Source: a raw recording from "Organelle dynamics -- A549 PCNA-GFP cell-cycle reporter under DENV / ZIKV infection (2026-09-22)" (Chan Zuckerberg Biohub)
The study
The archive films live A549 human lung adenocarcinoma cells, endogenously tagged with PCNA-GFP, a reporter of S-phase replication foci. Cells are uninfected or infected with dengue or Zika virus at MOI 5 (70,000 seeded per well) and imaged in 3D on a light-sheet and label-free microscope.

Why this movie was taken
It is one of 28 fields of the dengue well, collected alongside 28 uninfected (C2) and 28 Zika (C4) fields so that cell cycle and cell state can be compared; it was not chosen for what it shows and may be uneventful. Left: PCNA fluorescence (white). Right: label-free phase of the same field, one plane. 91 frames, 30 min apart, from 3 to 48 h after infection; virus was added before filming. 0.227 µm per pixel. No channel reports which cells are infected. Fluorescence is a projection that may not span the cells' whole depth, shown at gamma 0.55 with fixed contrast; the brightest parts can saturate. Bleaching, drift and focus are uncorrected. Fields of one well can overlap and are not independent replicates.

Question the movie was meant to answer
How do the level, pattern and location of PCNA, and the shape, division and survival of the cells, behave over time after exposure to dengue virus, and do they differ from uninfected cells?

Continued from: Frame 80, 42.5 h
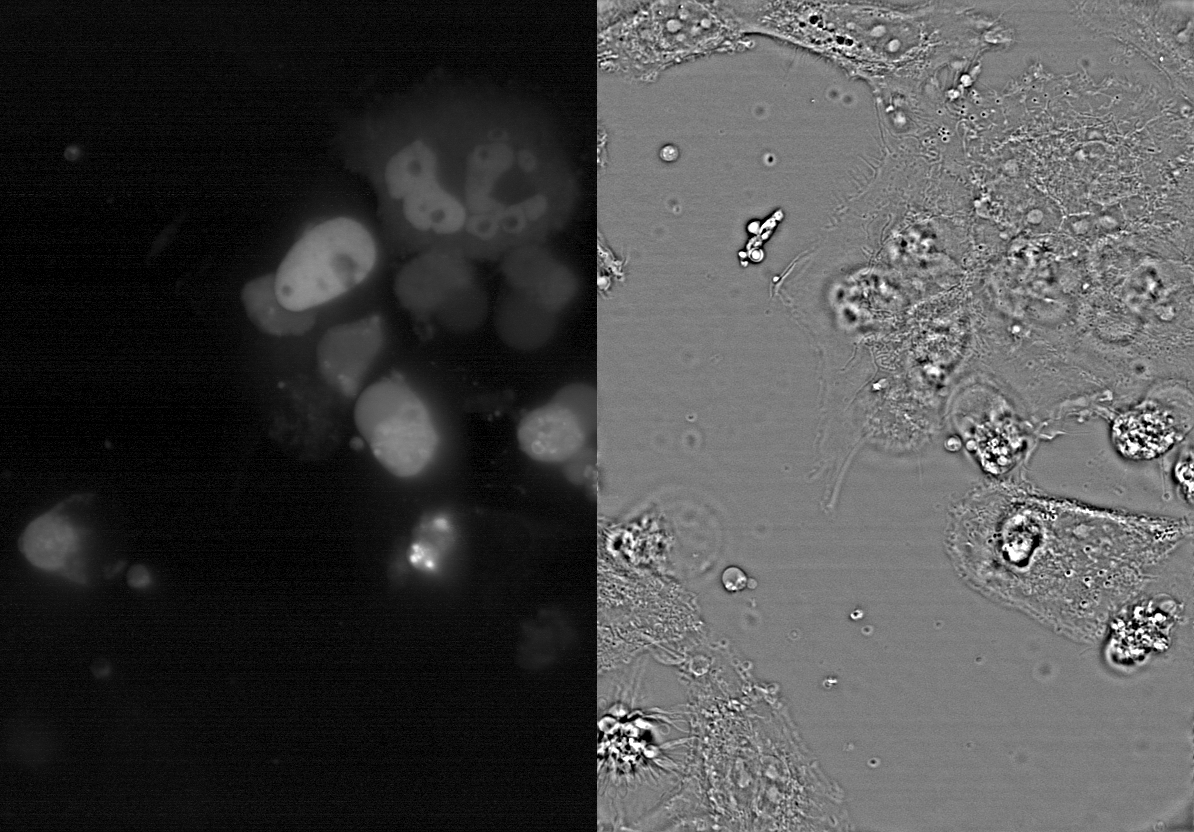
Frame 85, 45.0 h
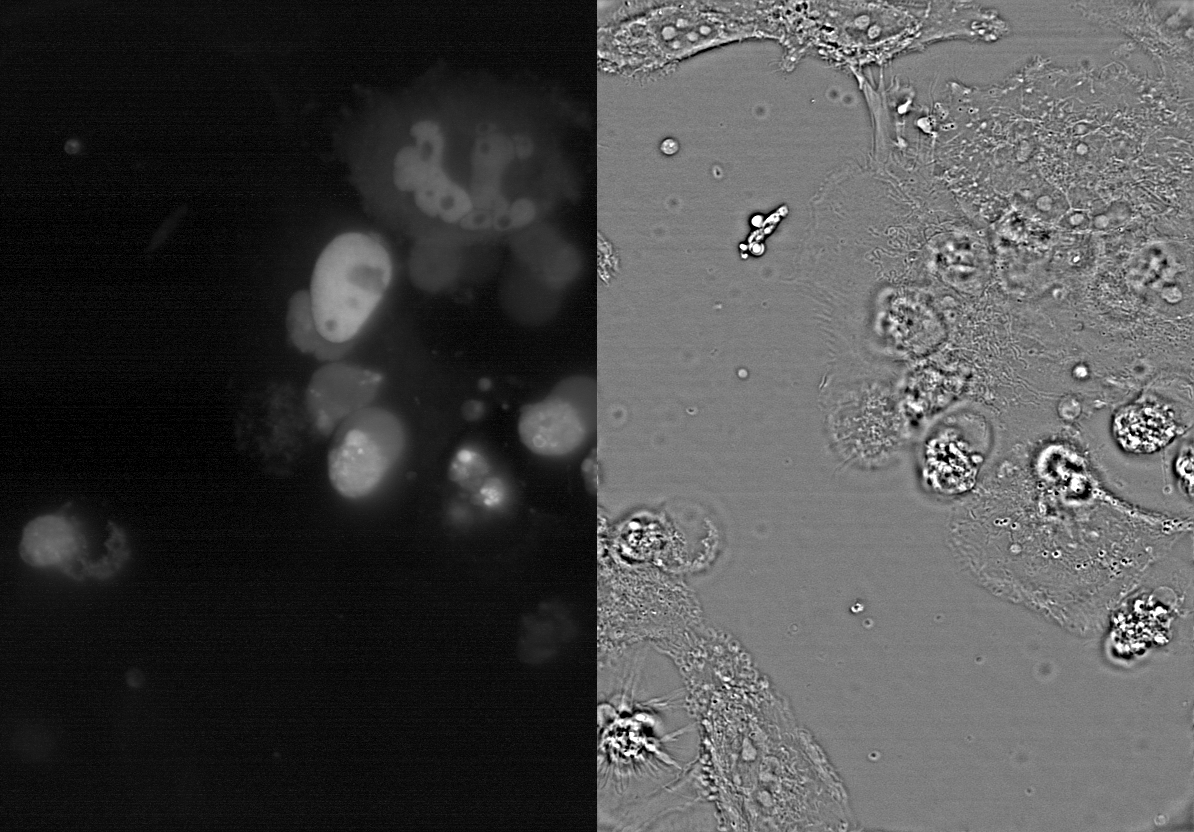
The surviving migratory cell repolarises rather than resuming its advance or dividing. Its tail toward the lower group detaches by about 44.5 h, its nucleus is pulled several micrometres further back into the island, and a broad fan-shaped lamella spreads at its upper free margin by 45 h. Probably contractility released the old adhesions while actin protrusion restarted elsewhere. PCNA stays even about 7 h after the speckles faded and is now nearly twice as bright as at 37 h, so the cell accumulates PCNA without entering mitosis. A simple G2 is less likely; arrest, after speckles that never marked a full S phase, fits better.

The lobed nuclei now meet end to end as a chain of PCNA-positive lobes, strengthening the case for a shared cytoplasm without proving fusion.

At the lower-left island, the corpse's ragged, PCNA-lined bleb turns from one side to another by 44.5-45 h, as it has done repeatedly since 35 h, so rotation explains its changing look better than rupture. In the lower island, the corpse with condensed fragments separates into two clumps and rides on the spread cell as that cell extends toward the upper island. I see no new death or mitosis.

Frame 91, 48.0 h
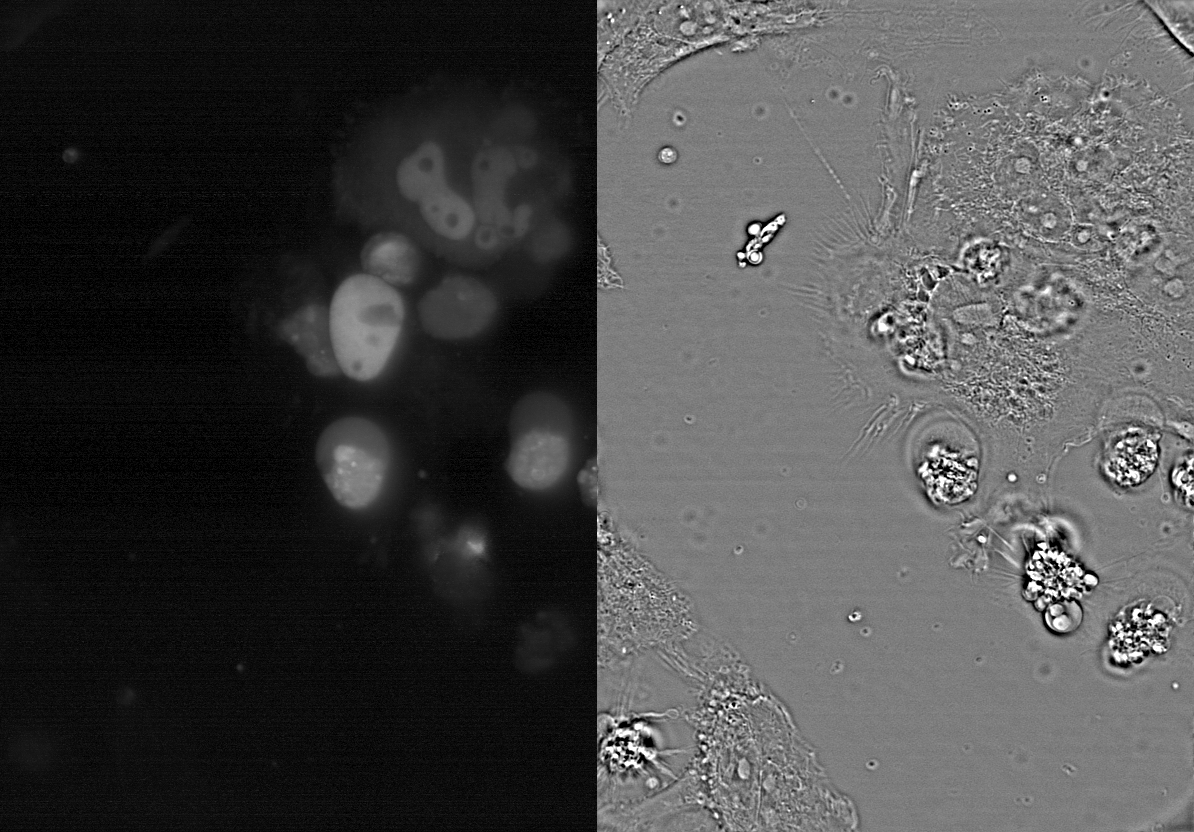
Death has not ended at 48 h: the lower-island cell that was vacuolated at 23 h, lost most of its vacuoles by 31 h and then stayed spread under its dead neighbours collapses between 46.5 and 47.0 h. Its lamella vanishes and the cell becomes a blebbing mass that pulls the PCNA-positive corpse with it, then lies on retraction fibres by 48 h with a large clear bleb. Apoptosis-like contraction is likely, but its PCNA is too low to show nuclear breakup. It outlived its neighbours by 16 h or more, so vacuolation did not predict early death.

The migratory cell stays alive and spread, with its nucleus shifting further into the island. Its PCNA remains even and high 10 h after the speckles faded and no mitosis follows, favouring prolonged G2 or arrest.

The lobed nuclei separate slightly again within continuous cytoplasmic PCNA, so their contact at 45 h was not nuclear fusion; shared cytoplasm remains possible. The lower-left corpse detaches and probably drifts to the upper island by 46 h, still carrying its ragged bleb. The lower-left daughter that stopped blebbing by 39 h stays spread.

Without infection labels or controls here, dengue remains an unproven cause.

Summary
PCNA clamps load at replication sites during S phase, disperse when replication ends, and spread through the cell when the nuclear envelope breaks down in mitosis. These A549 cells cycled normally at first: three upper-island cells and a lower-island late-S cell reached mitosis by 11 h. Three of their daughters began S phase at 13-16.5 h, but their strong foci faded within a few hours and none divided. From 23 h death dominated: cells contracted, blebbed and broke up their nuclei, eight by 31 h, with and without replication foci. Corpses then swelled and their PCNA evened out, consistent with apoptosis-like death passing into secondary necrosis. Low-signal cells still divided, one clearly at 33-33.5 h, while its neighbour died by 35 h. Survivors included two lobed-nucleus sisters and a migratory cell that ended S phase near 13.5 h, was briefly speckled at 33-36 h, and roughly doubled its PCNA from 37 to 48 h without dividing. A formerly vacuolated lower-island cell collapsed at 46.5-47 h.

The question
This movie answers partly. Normal-looking S phases and divisions run from 3 to about 15 h, so exposure caused no general early block. Then replication patterns fade early, survival falls sharply at 23-31 h (27 h frame), and no PCNA-positive cell clearly divides after 11.5 h. PCNA goes from foci to condensed or fragmented bodies, then to even, fading signal in corpses (39 and 48 h). Three uninfected fields, sampled every few hours, instead fill in toward confluence, with mitoses into the second day and far fewer corpses; in one, a nucleus kept foci for about 18 h, ended in late-S clumps and divided. Two other dengue fields collect corpses from about 18-24 h. The difference points to a dengue-well effect, but each condition is one well and no label shows infection. Uninfected fields also contain lobed nuclei and a cell held rounded for about 9 h, so imaging stress contributes; dimming may include bleaching or focus.

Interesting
1. Three daughters entered S, lost strong foci within about 2-5 h and died or waited without mitosis, whereas uninfected S phases ran about 15-18 h. Replication may slow or stall before death (moderate confidence; three cells). The cytoplasm-bright cell's 15 h S phase was not slow. Test with EdU pulses, γH2AX and phospho-Chk1, with dengue NS3 staining.

2. Sister cells shared fates: the 7.5 h daughters contracted in the same half hour at 24 h, the 9.0 h daughters at 29.0 and 29.5 h, and the lobed 11.5 h sisters both survived. Inherited protein levels, shared infection or contact could explain this (moderate confidence on timing, low on cause; three pairs). Test by lineage tracking across C2 and C3 with an infection reporter.

3. Corpses kept PCNA for hours and inflated smooth PCNA-filled blebs. Internal barriers may fail well before the plasma membrane ruptures (moderate confidence). Test with a membrane-impermeant DNA dye, annexin V and a caspase reporter, adding caspase or gasdermin inhibition.

